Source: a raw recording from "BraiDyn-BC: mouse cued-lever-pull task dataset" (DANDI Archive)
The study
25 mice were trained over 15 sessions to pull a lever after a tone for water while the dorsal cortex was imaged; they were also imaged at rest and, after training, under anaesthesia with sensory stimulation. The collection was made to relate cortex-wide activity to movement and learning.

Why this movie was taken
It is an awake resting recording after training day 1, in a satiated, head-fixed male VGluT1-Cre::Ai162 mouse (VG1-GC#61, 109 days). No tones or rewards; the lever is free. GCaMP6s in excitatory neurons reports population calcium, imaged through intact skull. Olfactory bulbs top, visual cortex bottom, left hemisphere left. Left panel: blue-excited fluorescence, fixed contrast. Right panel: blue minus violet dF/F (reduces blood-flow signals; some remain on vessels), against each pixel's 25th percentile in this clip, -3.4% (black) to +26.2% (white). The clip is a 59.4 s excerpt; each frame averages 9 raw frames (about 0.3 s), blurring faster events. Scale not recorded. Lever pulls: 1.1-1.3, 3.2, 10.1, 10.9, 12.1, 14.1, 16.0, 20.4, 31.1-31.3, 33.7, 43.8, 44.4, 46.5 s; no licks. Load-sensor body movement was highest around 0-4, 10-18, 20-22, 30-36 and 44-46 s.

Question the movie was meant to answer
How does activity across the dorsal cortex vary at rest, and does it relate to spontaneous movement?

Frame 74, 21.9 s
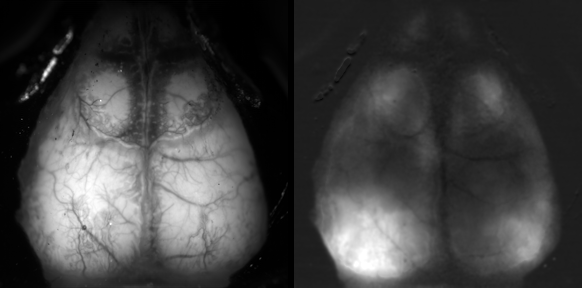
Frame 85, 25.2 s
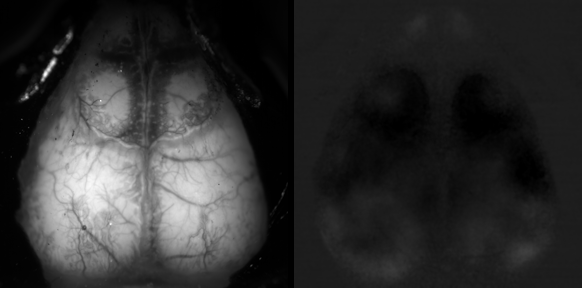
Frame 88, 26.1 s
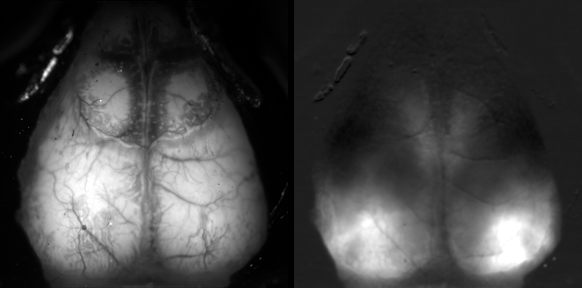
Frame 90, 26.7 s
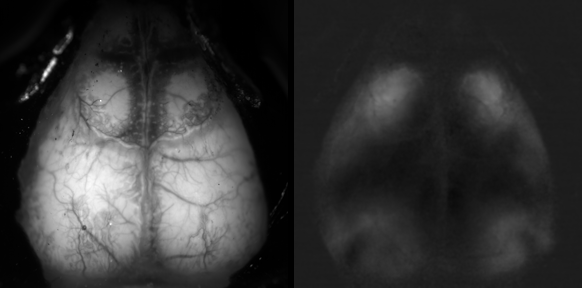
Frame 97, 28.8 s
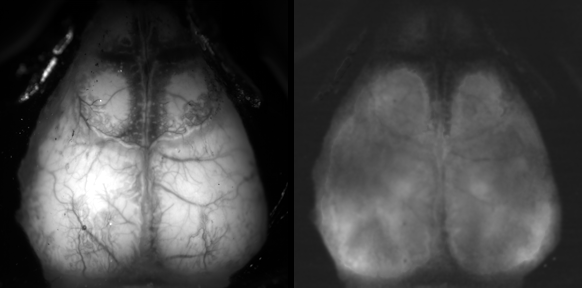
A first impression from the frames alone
Two classes of large event: abrupt surges at rest that vanish in about 0.3 s, and movement-linked surges that decay over about 1 s. The surges at 26.1, 28.8, 50.4 and 59.1 s lose about half or more of their signal by the next frame, whereas those at 3.0 and 34.2 s take about a second to halve in the same tissue with the same sensor. GCaMP6s kinetics alone should not differ between events, so the fast class needs another cause: very brief synchronous firing seen mainly through fine processes, active silencing, or a non-calcium contribution. Other work has reported brief, large, interictal-like cortical events in some GCaMP6 transgenic lines. Whether VGluT1-Cre::Ai162 mice show them is not established by this movie, but abrupt onset, high amplitude, wide bilateral spread and a following lull make it worth excluding. If present, they would contaminate estimates of resting connectivity.

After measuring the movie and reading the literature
Brief cortical flashes versus longer movement surges
In one minute from one mouse, all eight brief brain-wide flashes that could be timed faded by half in under half a second while three surges during movement took about one to four seconds, a difference that may simply reflect how long the neurons were driven, although that cause was not tested directly.

What could not be tested comes first: no unaveraged 30 Hz traces, LFP, video, measured Ai162 sensor kernel or second genotype were available, so the cause is inferred.

What is seen is a real difference in fading. In visual cortex of this one mouse, 8 of 8 brief events halve within 0.26-0.42 s, and 3 of 3 movement surges take 0.87-3.8 s. Six of the 8 lose half or more by the next frame. The blue channel alone shows it, implied violet change is small and image shifts are 0.08 px or less. Frame averaging blurs brief events but cannot make surges last seconds.

The two-class claim is weaker. Pooled widths over six movies barely favour two components, and narrow peaks are no commoner than in surrogates in any movie; the spread of widths does exceed surrogates in some traces, including this movie's whole-cortex trace. Only 6 of 10 large narrow events fall in below-average movement bins, and the link to stillness appears in two of five other movies.

The simplest reading is that one sensor reports drives of different length. A GCaMP half-decay of 0.30-0.40 s gives brief responses to brief input and two-second responses to two-second input, and 360 ms is published for a Thy1-GCaMP6s line. It is not a perfect fit: two-frame losses in 7 of 8 visual events exceed the model, and the good single-kernel fit uses an assumed floor below the observed minimum. A lull in firing after the flashes may well add to the fall; 6 of 9 events dip below their pre-event minimum. Brief synchronous firing, one of the first reader's options, fits; pathology and non-calcium signals are not required.

Interictal-like events are unlikely in this movie. Published ones are antero-lateral, usually weak in visual cortex, nearly always symmetric and form a separate cluster. Here they are visual-dominant, some change side, and their maps resemble the 3.0 s surge. The dataset paper cites that work and states its animals showed no such activity, pointing to Fig. S2a,b, which could not be viewed. Strong fluctuations at rest and visual-to-motor waves are already described.

One loose end speaks against closing the question: rec_16130757 has 13 narrow events of 11-30% whole-cortex dF/F, mostly symmetric and strong frontally, with uniform widths but variable maps. It deserves a check at 30 Hz.

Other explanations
1) Interictal-like events: ~8% in this movie. For: brief, large, wide, 0.17 per s (published 0.1-0.5 Hz). Against: 2 of 10 whole-cortex prominences exceed 10%, though most visual-ROI prominences of narrow events in a check are between 8 and 21%; published events are largest antero-laterally, usually weak in visual cortex and nearly always symmetric, while these are visual-dominant with changing side in some (asymmetry +0.32, -0.21, +0.27 at 21.9, 40.8, 50.4 s; but within 0.09 of zero in 5 of 9); no separate tall-narrow cluster; the authors report none. Not tested: LFP.
2) Lull or active silencing: ~45% as a contributor, ~15% as the main cause. Seven of 9 main-movie narrow events with known sequel... dip below their pre-event minimum by 0.4-2.6 points or do not: 6 dip (21.9, 24.3, 28.8, 40.8, 50.4, 54.9 s) and 3 do not (26.1, 53.4, 56.7 s). A lull and an undershoot of the subtraction cannot be separated here.
3) Fast-decaying fine processes: untested.
4) Blood-flow, light or motion artefact: <3%.
5) Unrecorded eye, face or whisker movement triggering the flashes: ~30%, compatible with the best explanation; untested.
6) A continuum of durations rather than two classes: ~65%, compatible with the best explanation.

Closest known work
Nearest: PMC5604087 (opened): prominence-versus-width test for brief, large, wide events in GCaMP6 mice. Differs: antero-lateral, symmetric, distinct cluster, LFP-confirmed, mostly Emx1-Cre;Ai93; Ai162 is not in the tables read; Slc17a7-Cre;Camk2a-tTA;Ai93 1/5, Slc17a7-Cre;Ai95 0/7.
PMC12307678 (opened): same dataset; reports no aberrant events.
PMC10592480 (opened): sensory activation at locomotion and strong, symmetric fluctuations in quiet rest. Differs: jRGECO1a, correlations rather than decay, resting events more anterior.
PMC5401891 (opened): slow-wave motifs including visual-to-motor. Differs: voltage indicator, recovery from anaesthesia.
PMC4177405 (opened): GCaMP6s half-decay 360-650 ms in Thy1 lines.
PMC8060029 (opened): GCaMP6 spike responses; the decay numbers were not in the passages returned.
PMC6086366 (from memory; not in the open collection).
Left as new: only the paired decay numbers in this clip, a new case of known resting and movement activity.

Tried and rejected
Saturation, duplicate frames and image shift as causes. Blood-flow subtraction as cause. Two discrete classes: not supported by mixture model or narrow-peak count, though width spread gives mixed support (its forward model crashed and was rerun as). A distinct map for the brief events: their maps correlate 0.69-0.92 with the 3.0 s surge and 0.55-0.91 with 34.2 s, but only -0.17 to 0.40 with 44.7 s, so the movement surges themselves differ. Searches for interictal-like events in Ai162 returned no direct study.
Averaging, projection and excerpt: 9-frame averaging blurs brief events and makes the next-frame loss depend on frame phase (0.05-0.49 at 0.30 s half-decay), so single-frame losses are unreliable event by event, but it cannot produce seconds-long surges. The per-pixel 25th-percentile baseline affects loss values, so floor-referenced half-times are also given. The clip is one minute of a 10 min session; the share of each kind of event cannot be generalised. Depth is projected, so somata and processes cannot be told apart.

